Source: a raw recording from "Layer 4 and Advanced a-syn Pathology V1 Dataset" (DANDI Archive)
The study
Alpha-synuclein preformed fibrils, which seed Lewy-like aggregates, were injected into mouse primary visual cortex (V1), and neuronal calcium was imaged there in vivo to follow layer 4 activity 3-6 months later and, in another mouse line, activity at an advanced stage of pathology.

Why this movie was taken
It is a visual stimulation run (labelled DG, read as drifting gratings) in live Scnn1a-Cre:GCaMP8s mouse 1271, 6 months after injection. The file does not say whether this mouse got fibrils or was a control; stimulus times are not stored. Two-photon imaging of GCaMP8s, mainly in layer 4 excitatory neurons, which brightens when they fire; it does not label aggregates. Left: fluorescence, fixed contrast. Right: same field, dF/F above each pixel's 30th percentile in this clip, 0% (black) to +64% (white); fine speckle is noise, embossed edges are tissue motion. Raw rate 10 Hz, 4 frames averaged, so 0.4 s per frame; 150 frames, 0-59.6 s of clip time, from raw frames 665-1264 of 1500. Rigidly aligned (largest shift 2 px), smoothed, resized; bleaching not corrected. No scale; the picture may be rotated or mirrored.

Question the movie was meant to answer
Which cells, if any, change their calcium signal during the run, when, and are the changes shared or separate?

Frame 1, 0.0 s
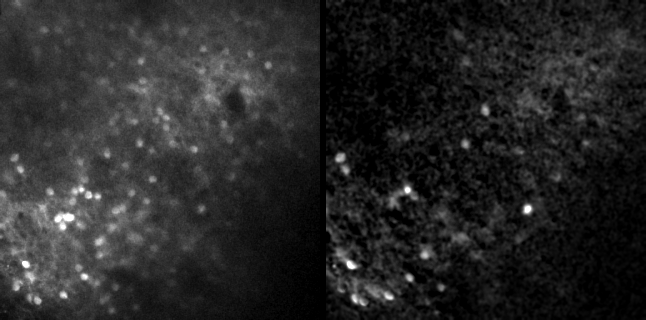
Layer 4 excitatory neurons of primary visual cortex make up most of this field, their small round somata set in a haze of neuropil, and a dark oval among them is probably a blood vessel. Layer 4 is the main cortical target of visual thalamic input; its spiny cells excite one another and drive layer 2/3, while inhibitory interneurons, largely unlabelled here, restrain them. When a cell spikes, calcium enters through voltage-gated channels and binds GCaMP8s, which brightens quickly and fades over hundreds of milliseconds as calcium is cleared. Gratings should therefore recruit different cells according to orientation and receptive field, and fibril-seeded synuclein could alter that recruitment, though this mouse's treatment is unknown.

At the start, the population is sparsely active: roughly a dozen scattered somata stand above their own baselines, while most stay near theirs. Activity and resting brightness separate clearly. One isolated, dim soma on the sparsely labelled side has one of the strongest dF/F signals, whereas the brightest tight cluster barely registers, so its glow probably reflects high indicator expression or steadily raised calcium. Neuropil around the vessel is faintly elevated, perhaps from diffuse axonal and dendritic activity. One frame cannot show whether these cells were driven by a grating or fired spontaneously.

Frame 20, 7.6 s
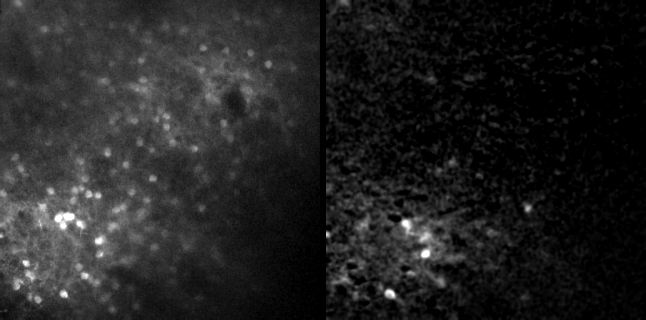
The active set turns over within seconds, consistent with brief, separate spike bursts rather than a lasting shared response. Most somata active at the start, including the pair at the tissue's edge, have faded. A soma above the brightest cluster dims by 1.2 s, flares again at 2.4 s, then subsides, and the isolated dim cell decays by 4 s and is modestly active again now.

Around 5.2 s the neuropil rises across much of the field while few somata stand out. This may be shared, subthreshold-like input or fine-process activity, though axial tissue motion could mimic it. The brightest cluster stays near baseline.

By 7.6 s that broad rise has receded. Instead, a soma beside the cluster and one just beyond it brighten strongly with the neuropil between them, and a third flares farther off. Neighbours probably share thalamic or recurrent drive here, but displaced edges show some motion, and without stimulus times a grating response cannot be assigned.

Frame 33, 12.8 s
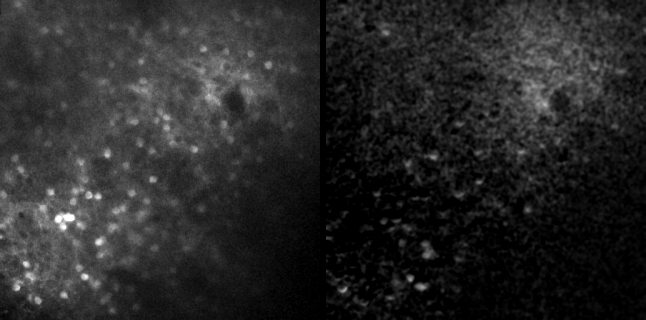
A small subset of layer 4 neurons fires on staggered schedules here, not as one ensemble. The isolated dim cell holds a plateau from 8.0 to 10.0 s and is almost silent by 11.2 s. It was also active at the start and modestly near 5 s, so it repeats, but a few episodes cannot establish stimulus locking. Beyond the brightest cluster, a close pair stays raised through 10.4 s, and one of the two brightens again at 12.0 s. A nearby soma already active with them at 8.0 s dips, then climbs to become the strongest signal at 10.4-11.2 s. Such plateaus outlast GCaMP8s decay, so these cells probably kept spiking, perhaps through recurrent excitation or sustained thalamic drive.

The neuropil behaves differently: it is raised at 8.4 s and from 9.6 to 10.4 s, quiet almost everywhere at 11.2 s, then brightens at 12.8 s around the vessel, whose lumen stays dark, with few somata joining. This regional rise could be synchronized activity in dendrites and local axons, but simultaneous darkening and displaced edges around the cluster make axial motion a serious alternative.

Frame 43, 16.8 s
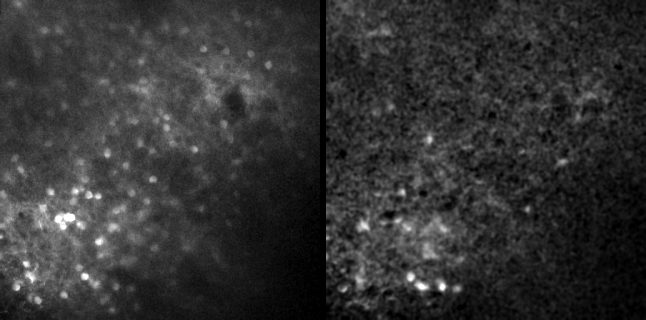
The neurons in the densely labelled region, beyond the brightest cluster, become the most active group, recruited stepwise. Of four somata in a row near the tissue's edge, two are already raised at 12.8 s and persist. A third flares at 13.6 s, fades by 14.8 s, then returns strongly by 15.6 s, and the fourth joins weakly and is clear by 16.8 s. This build-up suggests renewed spiking under partly shared drive, perhaps recurrent or thalamic. A dim soma on the sparsely labelled side, probably the earlier repeater, stays modestly raised on its own schedule.

Neuropil activity has shifted: the rise around the vessel, which had spread across the field by 13.2 s, is gone by 14.0 s, while at 16.0 s the neuropil lifts only slightly in the dense region, alongside its somata. By 16.4-16.8 s a rise of roughly 10% spans the whole field, about 4 s after the previous one, with a few scattered somata. The local lift probably includes real dendritic and axonal calcium, but the dark patches beside the cluster keep motion a possible contributor, especially to the abrupt field-wide rise.

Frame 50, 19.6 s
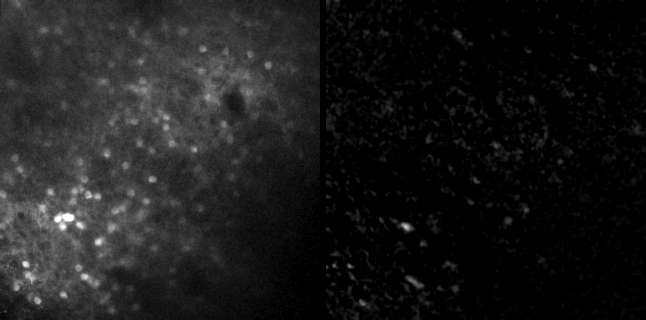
Activity passes from one small group of layer 4 neurons to another. The first soma of the edge row fades by 17.6 s; the other three stay bright through 18.0 s, then decay together, leaving little by 19.2 s. Their joint decline supports partly shared drive that has now waned. A distant pair peaks separately at 17.2-17.6 s and fades.

As the row declines, a soma beside the brightest cluster flares by 18.4 s, peaks at 18.8 s and still stands out at 19.6 s. This is probably a spike burst followed by calcium clearance. The cluster itself does not share the rise, so adjacency alone does not dictate firing.

At 19.6 s almost the whole field falls to baseline or below within 0.4 s. Field-wide signal has now risen roughly every 4 s, at 4.4-6, 8.4-10, 12.8-13.6 and 16.4-18.8 s, a regularity expected from repeated stimulus presentations. The swings scale with local brightness, which argues against added light from a screen. Shared neuropil drive fits, since neuropil in mouse V1 follows moving gratings more reliably than single cells do (layer 2/3; PMC5519560), but focus shifts tied to the stimulus would look similar.

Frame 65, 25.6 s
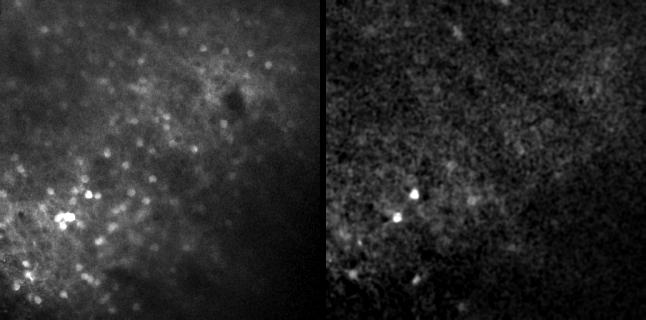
Two layer 4 neurons fire strongly and almost together at the end of a mostly quiet interval. One is a soma above the brightest cluster, next to the smaller one that flared at 2.4 s. The other lies at the cluster's edge, faintly raised at 24.8 s. Both climb at 25.2 s and are intense by 25.6 s, a rise expected from spike-driven calcium entry. Shared thalamic or recurrent drive could pair them, though one coincidence cannot show it. The earlier picture of a silent cluster needs narrowing: at least one member can respond despite its high resting glow, while the soma beside it that flared at 18.8 s has faded.

Before this, about a dozen scattered somata rise weakly around 21.6 s, including one near the tissue edge, and most have faded by 22.4 s. At 23.6 s a spot smaller than a soma brightens in the dense neuropil, perhaps a dendritic segment, and does so again at 25.2-25.6 s. The field-wide signal recovers by 20.8 s, sinks to a low at 23.2-24.4 s and rises again from 24.8 s, keeping its beat of about 4 s; it may mix stimulus-linked neuropil activity with axial motion.

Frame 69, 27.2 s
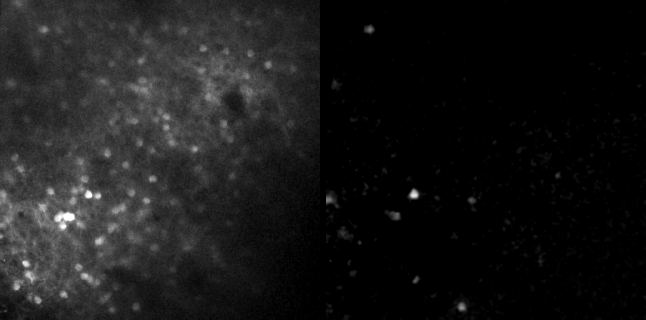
The pair that fired together now separates. The soma above the brightest cluster stays intense through 26.4 s and is only modestly dimmer by 27.2 s, whereas the cluster-edge neuron fades steadily from 26.0 s. If both were triggered by shared input, only the first probably kept spiking; the second's decline looks like calcium clearance after a short burst. A soma to the side of the pair, farther from the cluster, peaks weakly at 26.0 s.

Recruitment then jumps elsewhere: by 26.4 s an isolated soma far from the cluster brightens abruptly along with two others near the field border, then starts to fade. It lies on the opposite side of the field from the earlier repeater, which stays silent. Another soma, near a different border, rises by 26.8 s and is stronger at 27.2 s. Such distant, near-simultaneous onsets could reflect common tuning or chance.

The neuropil sinks in steps, then drops almost everywhere by 27.2 s while active somata remain visible. The low comes where the beat of about 4 s would place it, so waning stimulus-linked drive is plausible, though an axial shift could add to it: the cluster signal changes shape at the same moment.

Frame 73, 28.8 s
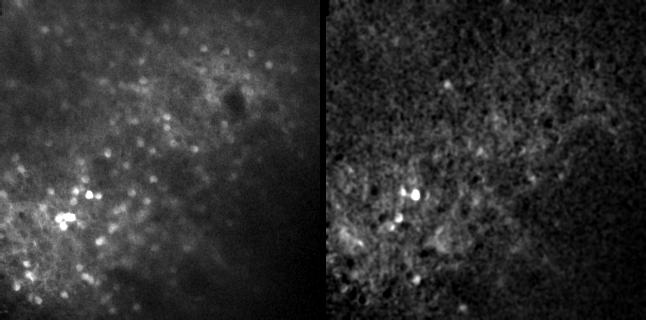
One layer 4 neuron, the soma above the brightest cluster, keeps its calcium high while most recent responders fall silent. Its signal strengthens again by 28.0 s and remains intense at 28.8 s, over three seconds after it lit up. GCaMP8s decay alone cannot explain this, so it probably kept spiking under continued thalamic or recurrent drive. Its former partner at the cluster edge is nearly at baseline by 27.6 s, and the isolated dim soma and the neurons near the field border fade too, suggesting shorter bursts. A soma farther beyond the cluster stays modestly raised throughout.

Signal then rises across the field in two steps, at 28.4 and 28.8 s. At the second, the soma beside the persistent neuron brightens, as do two spots on the cluster's edge and a small distant soma. Neuropil recruitment may contribute, but crescent-shaped edges and dark spots point to tissue motion. The neighbouring soma's rise is plausible firing; the cluster-edge spots are less secure.

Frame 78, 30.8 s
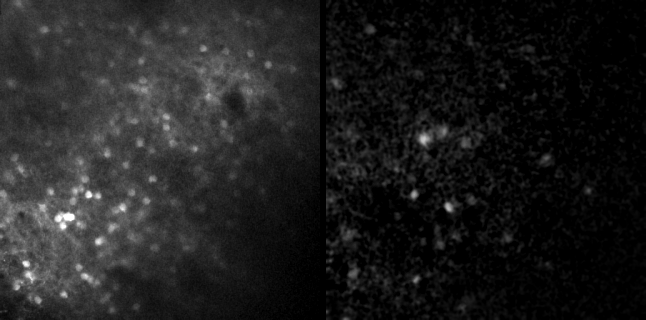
The small group around the persistent layer 4 neuron winds down and other cells take over. That neuron stays intense through 30.0 s, more than four seconds after onset, then begins to decline and is at about half its former signal by 30.8 s while the field darkens too; a loss this gradual looks like tapering spiking rather than an abrupt stop. A third soma just above it joins at 29.2 s and peaks around 29.6 s while the first neighbour is already fading, so local recruitment is staggered and probably partly recurrent. The soma farther beyond the cluster strengthens until 29.6 s and outlasts both. Another soma, off to the side, gives a shorter burst at 29.2 s.

The cluster-edge spots weaken by 29.6 s, then become displaced edges at 30.0 s, so their firing remains unproven.

By 30.8 s a new soma near the cluster and a small group farther away brighten as the field darkens. A uniform signal change cannot explain this contrast; fresh spiking is likely, though an axial shift could contribute.

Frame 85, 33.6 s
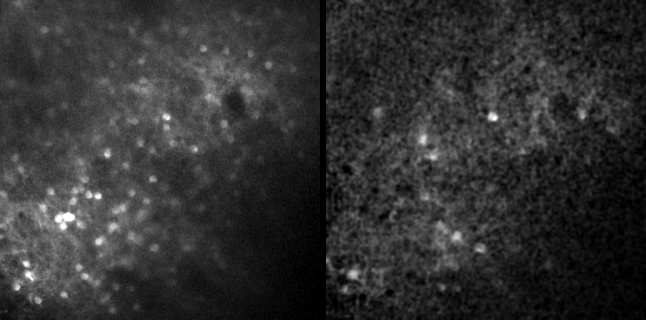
One layer 4 neuron now carries almost all the strong activity. Part of the small group that lit up away from the cluster at 30.8 s, it intensifies by 31.6 s as its neighbours fade, stays bright at 32.0 s when nearly everything else is at baseline, and is weaker from 33.2 s. GCaMP8s clears too fast to hold this plateau, so the cell probably kept firing. Its dim resting glow again shows that brightness does not predict responsiveness. The soma above the brightest cluster decays gradually through 32.0 s, and one in the dense region flares briefly at 31.6 s.

By 33.6 s recruitment spreads. A distant soma, only faint at 33.2 s, brightens sharply, while one just below the persistent neuron and two beyond the cluster strengthen after faint signals at 32.8 s.

The field-wide signal bottoms at 32.0 s, then rises, falls and rises again between 32.8 and 33.6 s. Neuropil activity may contribute, especially around the vessel, but this flicker keeps an optical or axial cause likely; the distant soma's sharp rise exceeds it.

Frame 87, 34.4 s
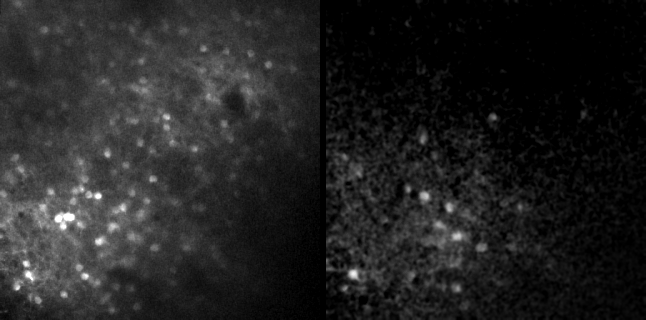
Activity in the layer 4 neurons shifts back toward the densely labelled region. A soma above the brightest cluster jumps from a faint rise to a strong signal by 34.0 s, consistent with a fresh spike burst. It touches the cell that held the long plateau from 25.6 s, which is itself near baseline now, so the two take turns. Another soma in this group follows, weak at 34.0 s and clearer at 34.4 s, while a soma beyond the cluster, already raised, stays bright throughout. This stagger fits partly shared local drive with separate spike timing. Near the tissue's edge, one cell peaks at 34.0 s and has dimmed sharply by 34.4 s, while a neighbour stays high, so adjacent cells still fire separately.

The distant soma that flared at 33.6 s is already fading at 34.0 s, probably as calcium clears after a short burst. Its further loss is harder to read: by 34.4 s signal falls about 10% around and beyond the vessel, but only a few percent in the dense region and on the repeater's sparsely labelled side. Waning neuropil input could begin there first, but tissue tilt or an optical change could produce such a gradient too.

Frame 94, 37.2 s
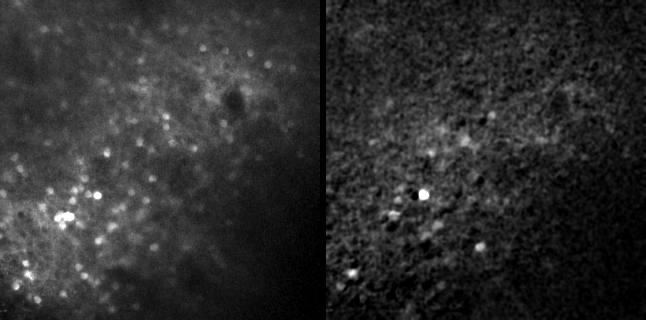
A layer 4 neuron above the brightest cluster, already active at 34.4 s, fires again, more strongly than before. It fades through 34.8 s as a small neighbour peaks, is modestly raised by 36.0 s, then climbs steeply at 36.4 s and is intense at 37.2 s. Such a climb suggests continuing spikes adding calcium faster than it is cleared. The soma touching it, which carried the plateau at 25.6-30.0 s, now stays at or below its own baseline, so shared input does not recruit neighbours equally; different tuning or local inhibition could separate them.

A second soma beyond the cluster strengthens by 36.4 s and stays high, perhaps under partly common drive, and a cell near the tissue's edge dims, then recovers by 37.2 s. Most other somata active at 34.4 s have faded.

The loss of signal reaches the dense region by 35.2 s, after the tissue around the vessel, then reverses across the field from 36.0-36.4 s, on the beat of about 4 s seen throughout. Stimulus-linked neuropil drive and a linked axial shift both remain possible. Neuropil and a few somata midway toward the vessel brighten by 37.2 s, possibly with real activity, but displaced edges make the cluster's apparent rise insecure.

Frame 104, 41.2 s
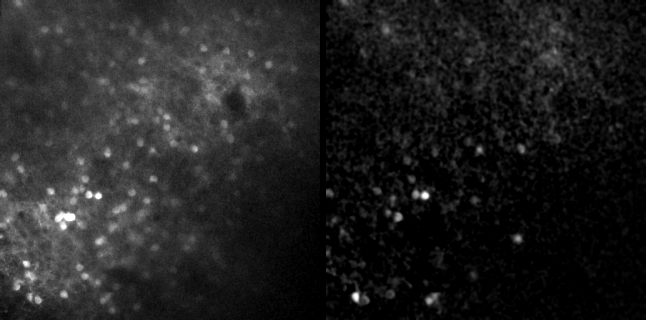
The layer 4 neuron above the brightest cluster fires persistently, and its silent neighbour eventually joins. The first soma stays intense until at least 40.4 s and is still bright at 41.2 s, almost five seconds after its climb, so it probably kept spiking. The neighbour, which held the plateau at 25.6-30.0 s, leaves baseline by 39.2 s, matches it by 39.6-40.4 s and is weak by 41.2 s, as expected from a shorter burst followed by clearance. The two can therefore fire together as well as apart, perhaps because recurrent drive built up or inhibition eased.

Midway toward the vessel, a soma peaks at 37.6 s and stays active to 38.8 s; a distant soma flares at 38.4-38.8 s. Two cells near the tissue's edge are strong by 40.0 s; one then fades while the other persists. By 40.4 s an isolated soma on the sparsely labelled side appears, a neighbour of the repeater, which is itself silent.

Field-wide signal stays high from 37.2 to 40.8 s, skipping one expected low; stronger drive or arousal could explain this. Neuropil peaks in the dense region at 39.2 s, then around the vessel by 40.4 s. The later fall spares mainly tissue around and beyond the vessel, so tilt or an optical change may contribute.

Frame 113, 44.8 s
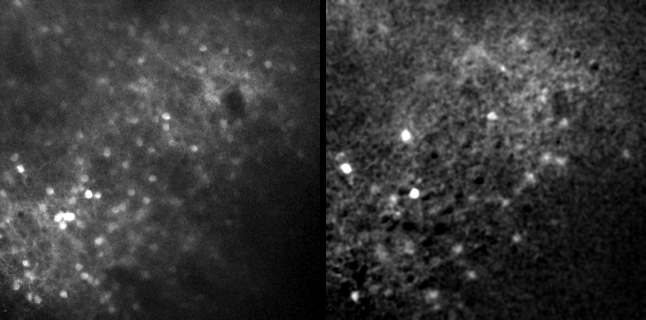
A new set of layer 4 neurons takes over as the earlier responders fall silent. In the pair above the brightest cluster, the soma that led from 36.4 s decays to a faint signal by 43.2 s, while its partner rises by 43.2 s, dips at 44.0 s and is intense at 44.8 s. The partner also held the plateau at 25.6-30.0 s, so the lead has passed back to it. This alternation argues against a fixed leader and suggests different tuning or shifting inhibition within partly shared drive.

By 43.2 s a soma near the field border lights up strongly with a tapering process beside it and a fainter one on another side, probably proximal dendrites in which back-propagating spikes admit calcium. It stays bright through 44.8 s, implying repeated spiking. A dim soma farther from the cluster rises with it, weakens at 44.0 s, then peaks at 44.8 s.

Field-wide signal collapses at 43.6-44.0 s, when these cells still stand out, then rebounds, again in step with the beat of about 4 s. At 44.8 s a soma toward the vessel brightens convincingly, but dark holes around the cluster suggest motion contributes to the broad rebound, so the fainter additions are less secure.

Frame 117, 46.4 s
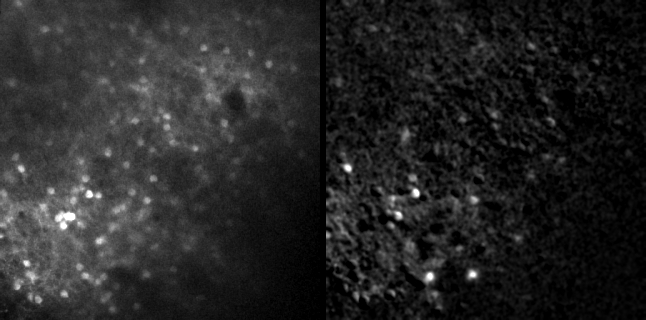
Activity in the layer 4 neurons moves to two somata well beyond the brightest cluster as one of the earlier leaders falls silent. The first strengthens from a faint signal by 45.2 s and stays high through 46.4 s, so it probably kept spiking. The second rises more slowly from 45.6 s and is strongest at 46.4 s while the field darkens, so a general signal change cannot explain it. Their staggered onsets suggest separate spike timing, even if they share some input.

The dim soma that peaked at 44.8 s holds through 46.0 s, then drops to a faint signal by 46.4 s, as expected from calcium clearance after firing ends. The soma at the field border and the one above the brightest cluster wane more slowly, and a neighbour above the latter joins briefly around 45.6 s.

Near the vessel, the soma that brightened at 44.8 s dims by 45.2 s and rises again at 45.6 s. Similarly slanted edges on other cells point to motion, but a sideways shift alone does not account for the return, so a smaller second burst is possible. The fall of neuropil signal by 46.4 s may be partly waning drive and partly axial or optical.

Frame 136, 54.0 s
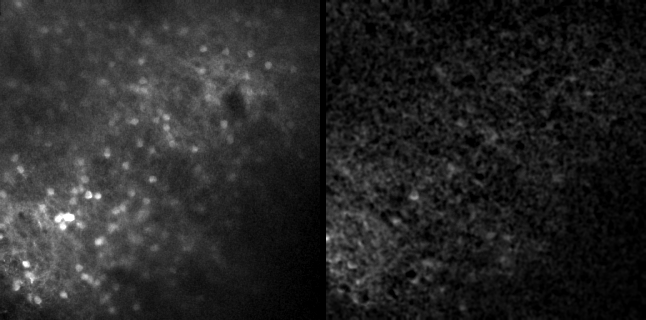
A few layer 4 neurons, most of them scattered, carry the activity before the population falls quiet. In the dense region, a soma near the tissue's edge flares by 47.2 s, is very strong at 48.0-48.4 s and then decays over several seconds. The close pair beyond the brightest cluster that was active at 8-10 s lights up again at 48.0 s, together with the isolated repeater, as it did then; common tuning could reunite them, but two coincidences do not prove it. The repeater peaks at 48.0 s and remains weakly raised to 52.8 s, so it probably fired more than once.

Of the two somata well beyond the cluster, the second has faded by 47.6 s, while the first declines to faint by 48.0 s and recovers by 49.2 s. The field-border soma, silent at 48.8 s, returns with its neighbour at 50.4 s; another flares at 51.6 s and is faint by 52.8 s, when a soma near the vessel brightens. By 54.0 s nearly all are quiet, with only a faint rise above the cluster.

Neuropil lifts in the dense region at 47.2-47.6 s, perhaps from local dendrites and axons. The uniform drop at 48.8 s falls outside the usual beat, so an optical or axial change is more likely there.

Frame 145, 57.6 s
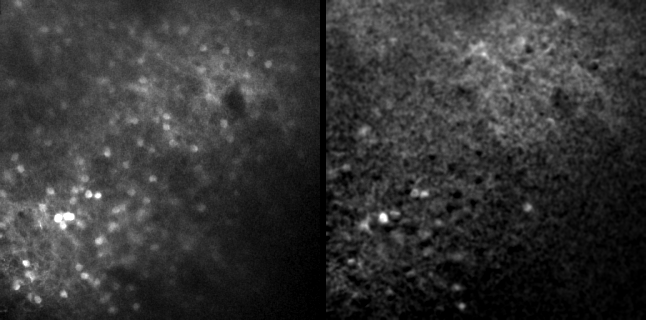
Layer 4 firing resumes in single neurons against a silent background, then one member of the brightest cluster responds. The soma above that cluster, only faint at 54.0 s, strengthens to 55.2 s as the surrounding field falls below baseline, so a general signal change cannot explain it. It is nearly gone by 56.0 s, fitting a short burst followed by calcium clearance. A soma near the field border, the one that rose modestly at 26.8-27.2 s rather than the border responder of 43-50 s, is intense at 55.2 s but declines only gradually through 57.6 s, suggesting tapering spiking.

At 57.6 s the cluster member becomes the strongest signal, and its fluorescence visibly grows while the adjoining member changes little. It began to rise at 57.2 s and is a different member from the one that fired at 25.6 s. Real spiking is therefore likely despite displaced edges nearby. The repeater and the pair above the cluster rise more modestly.

Neuropil around the vessel brightens from 56.8 s, again on the 4 s beat, while the lumen stays dark. Shared dendritic and axonal activity could contribute, but the broad gradient, weakest in sparsely labelled tissue, cannot exclude tilt or axial motion.

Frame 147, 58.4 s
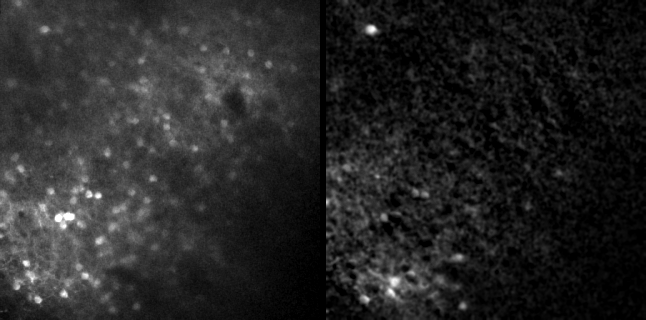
Layer 4 firing moves from the brightest cluster to a distant neuron and, separately, to the dense region near the tissue's edge. The cluster member is already weaker at 58.0 s and much reduced by 58.4 s, as expected when a short burst ends and calcium is cleared; the isolated dim soma also fades, while the pair above the cluster wanes more slowly. Another soma in the sparser tissue flares at 58.0 s and is then dimmer.

By 58.4 s a far-off soma, quiet just before, becomes the strongest signal, its fluorescence visibly growing as the field around it falls to baseline, so a fresh spike burst is likely. It is the same cell that flared at 26.4 s and at 38.4-38.8 s, so it too fires repeatedly in short bursts.

Neuropil around the vessel sinks in two steps while the dense region stays raised, its signal gathering around a few somata. Local recurrent or thalamic drive could explain that focus, though displaced edges leave some motion possible. The opposite regional trends rule out a uniform signal change as the whole cause, but not tilt.

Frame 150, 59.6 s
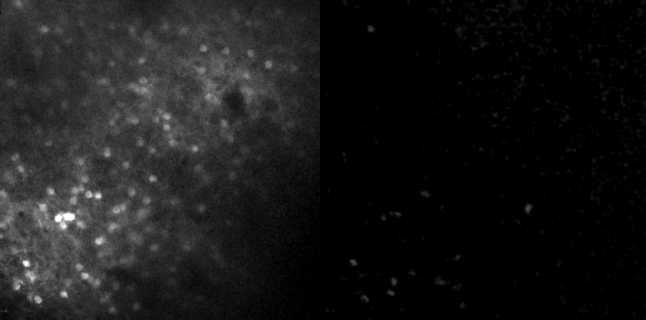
Layer 4 activity winds down to a few cells as the clip ends. The distant soma stays strong through 58.8 s, dims sharply by 59.2 s and is faint at 59.6 s, as expected from calcium clearance after a short burst. The focus near the tissue's edge weakens too, although one soma there emerges at 58.8 s, stands out most at 59.2 s and then fades, so it follows its own timing. By 59.6 s the isolated repeater on the sparsely labelled side brightens while nearly everything else is at or below baseline; modest fresh spiking is likely.

The dense region's neuropil signal shrinks at 58.8 s and is gone by 59.2 s, after the rest of the field has already darkened. This low falls where the 4 s beat places it, so waning stimulus-linked input probably contributes; a linked axial or optical component may exaggerate the somatic declines. The thin crescent on the brightest cluster is probably motion. Across the clip, somatic responses are mostly staggered and separate and follow the beat weakly if at all, whereas the field-wide signal keeps it; which grating, if any, drove each cell remains untested.

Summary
Layer 4 excitatory neurons in V1 receive thalamic input, excite one another and are restrained by inhibition. GCaMP8s reports their spike-driven calcium. Activity here was sparse and kept changing hands. About a dozen somata were active at 0.0 s, and most soon faded. A row in the dense region built up at 12.8-18.0 s. Two cells at and above the brightest cluster rose together at 25.6 s, but the upper one stayed high to 30.0 s while the other faded sooner. Activity then moved to a few scattered cells by 33.6 s. At 36.4-41.2 s a second soma above the cluster, touching the first, led; the first joined it late, then took over at 44.8 s. Two somata farther out followed by 46.4 s, and an edge cell and a close pair at 48.0 s. After a quiet spell near 54.0 s, a cluster member fired at 57.6 s and a distant cell at 58.4 s. Plateaus of several seconds imply continued spiking. Beneath this, field-wide signal swung by about 11% on average with a period of 4.0 s.

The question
The movie answers this partly. It shows clearly that a minority of neurons change their calcium signal, and roughly when. Somatic responses are mostly separate and staggered. Some sharing is plausible in the paired onset at 25.6 s and the row at 12.8-18.0 s, but these are too few to establish an ensemble. What is shared is the field-wide rhythm. A 4.0 s period is also the strongest component in four of five other grating runs from this dataset, in three mice, with its peak within about 0.7 s of the same phase counted from the start of each recording. That strongly suggests the stimulus cycle, although stimulus times are not stored. It does not prove neural origin: the swings scale with local brightness, which argues against added screen light, but they are about as large, as a fraction, in the brightest cluster as in neuropil, as a focus or gain change would also give. Sideways motion lacks a clear 4 s rhythm; axial motion is unmeasured. Single somata follow the beat weakly at most, so orientation-specific responses cannot be told from spontaneous firing. With treatment unknown, nothing can be attributed to synuclein.

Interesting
1. Two touching somata above the cluster alternate. One holds a plateau at 25.6-30.0 s and is silent when the other fires at 34.0 and 36.4-38.4 s; both are high at 39.6-40.4 s, and the first leads again at 44.8 s. This could reflect different tuning under shared input, or shifting inhibition. Confidence is fairly high that they are two cells, low about the cause. Test with their traces aligned to grating times and orientation.

2. The brightest cluster is mostly unresponsive, yet two different members probably fire, at 25.6 and 57.6 s, whereas a dim isolated soma fires repeatedly (0.0, 8.0-10.0 and 48.0 s). High resting glow could mean high expression or raised calcium; it also lowers dF/F. The contrast is fairly secure, the cause is not. Test with a co-expressed red reference, calcium lifetime imaging and later staining of the same cells.

3. The 4 s field-wide rhythm could be neuropil driven by each grating; in layer 2/3 neuropil follows moving gratings more reliably than single cells (PMC5519560). The dense region lags the tissue around the vessel by about 0.5 s, the high phase from 37.2 to 40.8 s skips one low, and the drop at 48.8 s is off-beat, so arousal or movement may be superimposed. Confidence in a stimulus link is good, in a neural origin moderate. Test with a calcium-insensitive channel, stimulus times, and running and pupil records.

